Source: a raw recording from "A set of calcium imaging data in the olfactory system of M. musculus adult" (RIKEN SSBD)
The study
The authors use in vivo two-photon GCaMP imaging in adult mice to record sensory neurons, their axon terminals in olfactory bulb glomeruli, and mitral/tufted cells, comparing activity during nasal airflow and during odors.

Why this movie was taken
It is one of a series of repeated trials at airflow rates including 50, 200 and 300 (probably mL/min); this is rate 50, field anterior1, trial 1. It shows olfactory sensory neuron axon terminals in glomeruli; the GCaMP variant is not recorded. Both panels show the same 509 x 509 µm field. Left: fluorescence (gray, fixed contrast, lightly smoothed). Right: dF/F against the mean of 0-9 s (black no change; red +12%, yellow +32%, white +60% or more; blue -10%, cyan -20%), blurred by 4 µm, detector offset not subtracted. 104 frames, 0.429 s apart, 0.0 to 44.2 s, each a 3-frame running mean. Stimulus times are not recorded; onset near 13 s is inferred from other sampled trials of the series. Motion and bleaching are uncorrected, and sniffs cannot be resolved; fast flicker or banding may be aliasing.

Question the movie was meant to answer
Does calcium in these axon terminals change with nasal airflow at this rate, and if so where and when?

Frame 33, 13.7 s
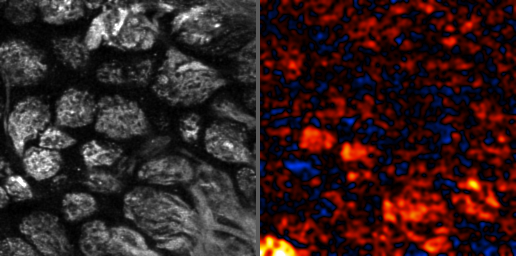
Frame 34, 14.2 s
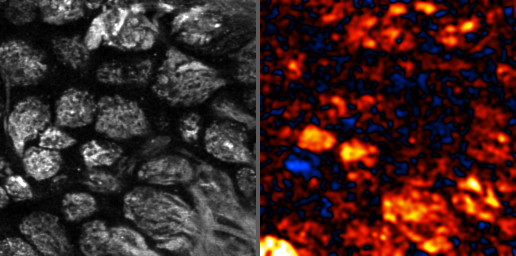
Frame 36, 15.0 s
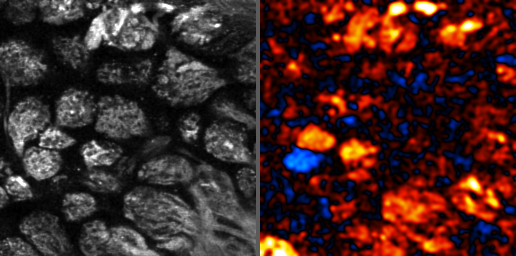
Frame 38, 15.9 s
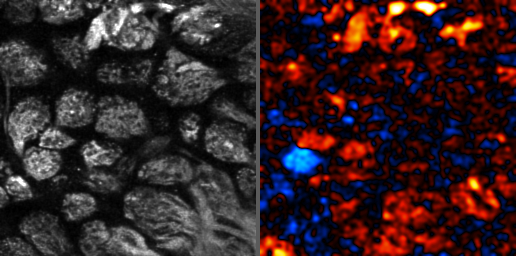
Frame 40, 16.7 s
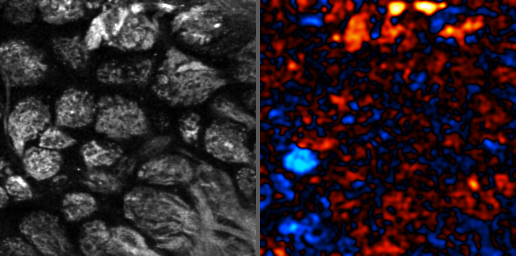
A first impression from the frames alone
A whole glomerulus of sensory axons loses calcium for about 30 s, starting with its neighbour's excitation and far outlasting it. Seen: the dip starts at 13.7 s as a partial strip while the adjacent wedge-shaped glomerulus rises. It fills the outline by 15.0-15.9 s, is deepest at about 16.7 s (about -16% on average), and is still patchily low at 44.2 s. Notes say it recurs in every trial examined. Known: GABA-B presynaptic inhibition usually lasts about seconds or less, so this duration is hard to explain by one brief inhibitory event. Inference: tonic receptor-driven firing is lost, through washout of ambient odor, receptor inhibition or flow-dependent suppression. Prolonged presynaptic inhibition remains possible.

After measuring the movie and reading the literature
Airflow dims one set of smell-nerve endings
In all six recordings checked, air passed through one mouse's nose lowered the calcium signal in one bright cluster of smell-nerve endings, and the signal recovered over many seconds; whether the cause lies in the nose or in the brain is not known.

Most airflow-responsive sensory axons here gain calcium; one compact bright glomerulus loses it, in 6 of 6 movies of one field. In the main movie the signal leaves baseline around 13.5 s, reaches -21% at 17.2 s and is -8% at the end. The dip is negative against every one of six control glomeruli in every trial, 36 of 36.

What is untested must be said first. Without an airflow log, no-flow trials, filtered air, blockers, a z-stack or a calcium-insensitive channel, neither cause nor freedom from a focus change is proven. Display choices can matter: the 3-frame mean blurs onset by about 0.4 s, spatial blur mixes the wedge into the upper edge, and no offset is subtracted. None produces a fall of this size, since the gray panel shows it independently of the dF/F panel and a half-pixel shift yields 2% at most. A single optical plane can turn axial motion into dimming. Modelling global image changes predicts part of it in 50_1 and 50_3, and the wrong sign in three others.

Two parts of the first reading change. The initial strip is mostly spill-over. The stimulus was probably about 11 s, as excited glomeruli at 200 and 300 stay up until about 24 s, so 30 s is stimulus plus slow recovery. The residual at 44 s is small and drift-dependent: raw values range from -13.8 to +3.6%.

Depth is -8 to -17% at rate 50, -22% at 200 and -29% at 300 raw, but the higher rates have one trial each. A second dipping glomerulus is not flow-graded.

Mechanism stays open. Loss of tonic drive in the nose, through washout of background odour or inhibition of the receptor or cell, is my leading inference at 45%: there is no preceding rise, and a box-shaped airflow drive fits best (R2 0.921). I first thought neighbour-driven inhibition fitted poorly. The direct test went against me: a 4.8-s low-pass of the wedge's signal, with one gain across rates, reaches R2 0.898. Slow bulb inhibition is therefore a serious rival (35%). Both signals follow airflow, so the fit cannot assign cause.

The source paper could not be opened. The nearest opened work, PMC7335155, mentions odour-evoked inhibitory responses in the same axon terminals; PMC13116878 covers airflow-shaped basal activity. What remains is an airflow-evoked case of a known kind of response, reproducible in one field, with its mechanism unknown.

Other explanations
1. Slow presynaptic or other bulb inhibition scaled by activity of excited glomeruli, about 35% (raised from 20% in my first version). The argument that the neighbour is nearly back by 16.7 s at rate 50 while the dip persists rejects only fast coupling; the filter fit in a check accommodates it. Another excited glomerulus fits less well (F, R2 0.766). Since the wedge itself reports airflow, this is correlation and cannot show direction or cause. Against: GABA-B reduction of OSN signals is described as largely intraglomerular (PMC7335155), and no excitation is seen in the dipping one.
2. Stimulus-locked focus change, about 12%. For: image-wide regression explains part in 50_1 and 50_3; red/blue doublets near the top. Against: wrong sign in 50_2, 200_1 and 300_1, outlined shape, tiny xy shift. A local axial shift is not excluded.
3. Haemodynamic absorption or pH, about 5%; not testable here.
4. Bleaching, saturation, display, undershoot, about 3%. Recovery and 1% saturation speak against the first three; the round glomerulus has no prior rise, unlike (42,232) and (228,140) in some trials.

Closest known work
Nearest opened: PMC7335155. Same: calcium in mouse OSN axon terminals, with inhibitory responses mentioned, more easily seen in glomeruli than somata. Differs: odours rather than airflow. What is left as new: an airflow-evoked fall in OSN terminals, in 1 glomerulus (plus 2 weaker ones) of one field, 6 of 6 movies.
PMC13116878 (opened): basal glomerular activity partly from endogenous and airflow-evoked OSN spiking, slightly from ambient odour; argues for graded decreases. Differs: no airflow-pulse suppression in OSN terminals in the passages read.
PMC3578271 (opened): odour-inhibited glomeruli and juxtaglomerular cells, attributed to bulb circuitry; not OSN-specific.
PMC9352350 (opened): odour map of OSN inputs; passages returned did not address it.
PMC7443284, Xu et al. 2020 (tried, unavailable); Inagaki et al. 2020 and Pfister et al. 2020 (not opened, seen as references): titles report receptor-driven modulation and OSN/receptor inhibition.
PMC5676773 (abstract only): Drosophila, odours inhibit OSNs by reducing constitutive receptor activity.

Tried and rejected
In-plane motion. Bleaching and saturation. Propagating strip: mostly explained by spill-over, resolution too coarse to say more. My own earlier claim that neighbour-driven inhibition fits poorly: withdrawn after a check. Global motion/defocus as the whole cause: fails in 6 of 6 by amount and in 3 of 6 by sign, but contributes in two. Brightness rule for dips: fails for a dim dipping glomerulus. Recovery fits at rate 50: unconstrained. First map in a check had an offset in the denominator only; redone in a check. Control-ROI choice: changes the dip by a few points, never its sign; single controls do respond slightly, e.g. (75,108) rises 8.3% at 13.5-14.5 s.

